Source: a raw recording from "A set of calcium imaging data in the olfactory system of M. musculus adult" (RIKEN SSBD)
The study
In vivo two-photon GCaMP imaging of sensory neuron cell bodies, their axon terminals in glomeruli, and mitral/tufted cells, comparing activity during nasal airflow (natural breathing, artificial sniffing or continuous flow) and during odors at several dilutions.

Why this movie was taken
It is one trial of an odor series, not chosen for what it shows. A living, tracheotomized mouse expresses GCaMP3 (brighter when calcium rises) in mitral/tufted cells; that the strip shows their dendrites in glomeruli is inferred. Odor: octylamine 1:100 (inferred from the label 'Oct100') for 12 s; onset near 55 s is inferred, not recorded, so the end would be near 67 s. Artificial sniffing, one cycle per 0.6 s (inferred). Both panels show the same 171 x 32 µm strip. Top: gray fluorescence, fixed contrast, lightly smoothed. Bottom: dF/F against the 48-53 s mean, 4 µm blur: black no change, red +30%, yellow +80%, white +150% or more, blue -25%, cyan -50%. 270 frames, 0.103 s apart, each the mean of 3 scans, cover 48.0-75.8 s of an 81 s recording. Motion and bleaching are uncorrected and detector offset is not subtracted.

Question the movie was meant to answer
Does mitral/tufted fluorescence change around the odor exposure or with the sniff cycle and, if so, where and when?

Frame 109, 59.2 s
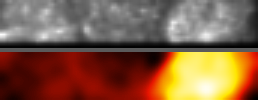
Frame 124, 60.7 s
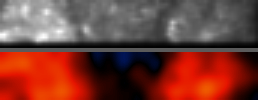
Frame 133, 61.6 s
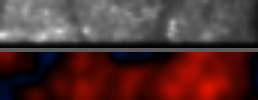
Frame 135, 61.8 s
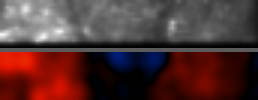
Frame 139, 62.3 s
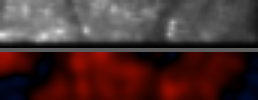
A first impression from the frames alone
Octylamine reverses the sniff timing of the middle glomerulus, and the new timing outlasts the odor. Before odor, the middle and first glomeruli pulse nearly in step (notes 1-2). From about 59 s the middle peaks in the first's troughs. The sheets show the exchange: first low and middle up at 61.6 and 62.3 s, the reverse at 61.8 and 66.2 s. Between about 62 and 66.8 s the middle's mean stays only a few percent above rest, so a slow average would call it unresponsive. The same phase runs through the after-odor plateau, its decay and the last small pulses, over eight seconds after the inferred odor end. Mitral and tufted cells are known to prefer different sniff phases. A lasting switch of dominant cell type, a change from excitation to sniff-locked inhibition (removing the early-phase pulse and leaving a rebound), or lingering odor are inferences. Persistence through plateau, decay and near-baseline states suggests a circuit-state change more than a direct effect of odor concentration.

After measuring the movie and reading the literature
Odor flips one glomerulus's sniff rhythm, outlasting the odor
In one mouse given a strong odor, one small processing unit of the smell centre stopped pulsing in time with its neighbour and began pulsing half a sniff out of step, staying so for about eight seconds after the odor is thought to have ended, in all four trials examined.

What cannot be tested comes first. There are no blanks, stimulus traces, other doses or other animals, so the cause of the effect and the odor's true end are inferred. The sample is one glomerulus in one mouse over four trials.

Within that sample the effect is clear. Mitral and tufted cells carry a rhythm with each sniff even without odor. The first and middle glomeruli pulse together at rest under a 0.6 s artificial sniff. With octylamine both respond at once, still in phase. Then, 3-4 s into the response, the middle pulse shrinks to nothing and returns half a cycle out of step. Antiphase cycles number 0 of 45 at rest, 0 of 16 in early odor, 28 of 28 in late odor and 48 of 48 after the inferred odor end, alike in 4 of 4 trials. The first glomerulus keeps its place on a fixed clock, though it is weak late, with 3 of 28 stray cycles.

Processing did not make it. Unfiltered cycle averages show it, and a synthetic trace with the same slow signal but no flip gives none. Averaging three scans leaves about six samples per cycle, too few to settle the exact waveform but enough for a half-cycle change. Focus is an unlikely cause, since the fine structure of the middle glomerulus is preserved and its neighbours change as much. Drift fails because amplitude passes through a null. Light from the third glomerulus fails because that field has a different phase and is silent after 67 s.

The null suggests two opposed sniff-locked drives whose balance changes; this is inference. Inhibition with rebound alone is insufficient, since late-odor troughs average above rest and peaks reach about +20%. Cell types cannot be separated.

Persistence is measured; its cause is not. Slow clearance of octylamine, release from sensory block, or a network afterimage could each give the rise at 67 s and its eight-second decay. Pulse size does not follow the slow signal, and saturation explains that poorly, which favours a lasting state; a slight fall in the last second and the simplicity of lingering odor speak the other way. All trials start in phase. The first reader's 'few percent above rest' holds in one of four trials.

The likely source, Iwata et al. 2017, was not open; a citing paper says it reports odor-evoked phase shifts. The nearest paper opened, PMC7378796, reports graded odor-evoked advance in putative mitral cells. A delayed half-cycle flip that outlasts the odor was not found in what could be read, but the two most relevant papers were closed. I score it a clean new case of a known kind.

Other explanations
1. Lasting circuit state (inhibition or a switch of dominant cell type) that outlives the odor: about 25%. For: antiphase near baseline, pulse size decoupled from the slow signal. Against: odor removal is not measured and lingering odor is sufficient.
2. Change from excitation to sniff-locked inhibition with rebound alone: about 10%. For: the new trough sits where the old peak was. Against: at 61-66.8 s the average troughs stay above the resting mean and the late peak reaches about +20%, so added excitation is needed.
3. Rhythm mismatch or drift: excluded (null crossing, flat phase on both sides, same 0.6 s period).
4. F1 moved instead: excluded.
5. Motion or focus: about 1%. Fine structure preserved, neighbours equally affected, whole glomerulus flips within its outline.
6. Out-of-focus light from F3: about 1%. F3 peaks near -120 to -140 deg and is silent after 67 s while F2 stays inverted.
7. Filtering, frame averaging or aliasing: about 1%. Synthetic no-flip control negative; unfiltered cycle averages show the flip.
8. A flip without odor, for example from time under artificial sniffing: about 2%, not tested because there are no blanks; timing relative to each trial's own onset argues against it.

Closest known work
Nearest paper opened: PMC7378796. Putative mitral cells advance from 269 to 207 ms after inhalation with excitatory odors; tufted cells keep their timing. Same: odor-evoked phase shift. Differs: single cells, graded advance; no half-cycle flip of a glomerulus and no post-odor period in the passages read.
Iwata et al. 2017 (not opened; known through PMC12506969, opened): apparently the same preparation and general effect. Unknown: delayed switch and persistence.
PMC3761593, Patterson et al. 2013 (not in the open collection; title only): odor afterimage and evolution after the first breath; may well cover persistence.
PMC8059884 (opened, passages): adapting, facilitating, suppressive and slowly decaying post-odor glutamate signals; no phase inversion in the passages read.
PMC4672005 (opened, passages): temporal profiles change with concentration and adaptation; units, awake.
PMC3610170 (opened, passages): apparent offset responses can come from sniff bursts; here the rhythm stayed near 0.6 s.
PMC6397952 (opened, one passage): responses to concentration decrements.
Left as possibly new: a seconds-late, half-cycle flip of a whole glomerulus, lasting about 8 s past the inferred odor end.

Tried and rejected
A whole-recording spectrum gave F2 about 1.70 Hz against 1.67 Hz for F1, resembling a period mismatch; windowed phases show one flip instead. Registration failed in one window of trial 6 (55-59 s, 8 px) and is not used there. A quadratic detrend of the last two cycles suggested fading (0.05-0.07); a joint fit gives 0.089 at 73.3 s and 0.071 at 74.9 s, so a slight late fall, which lingering odor would predict, cannot be excluded. Saturation as the reason for small plateau pulses is weakened, not excluded, by F3. Lead versus lag cannot be decided through a null. Trial 8 was not offered; two searches and two papers were unavailable.

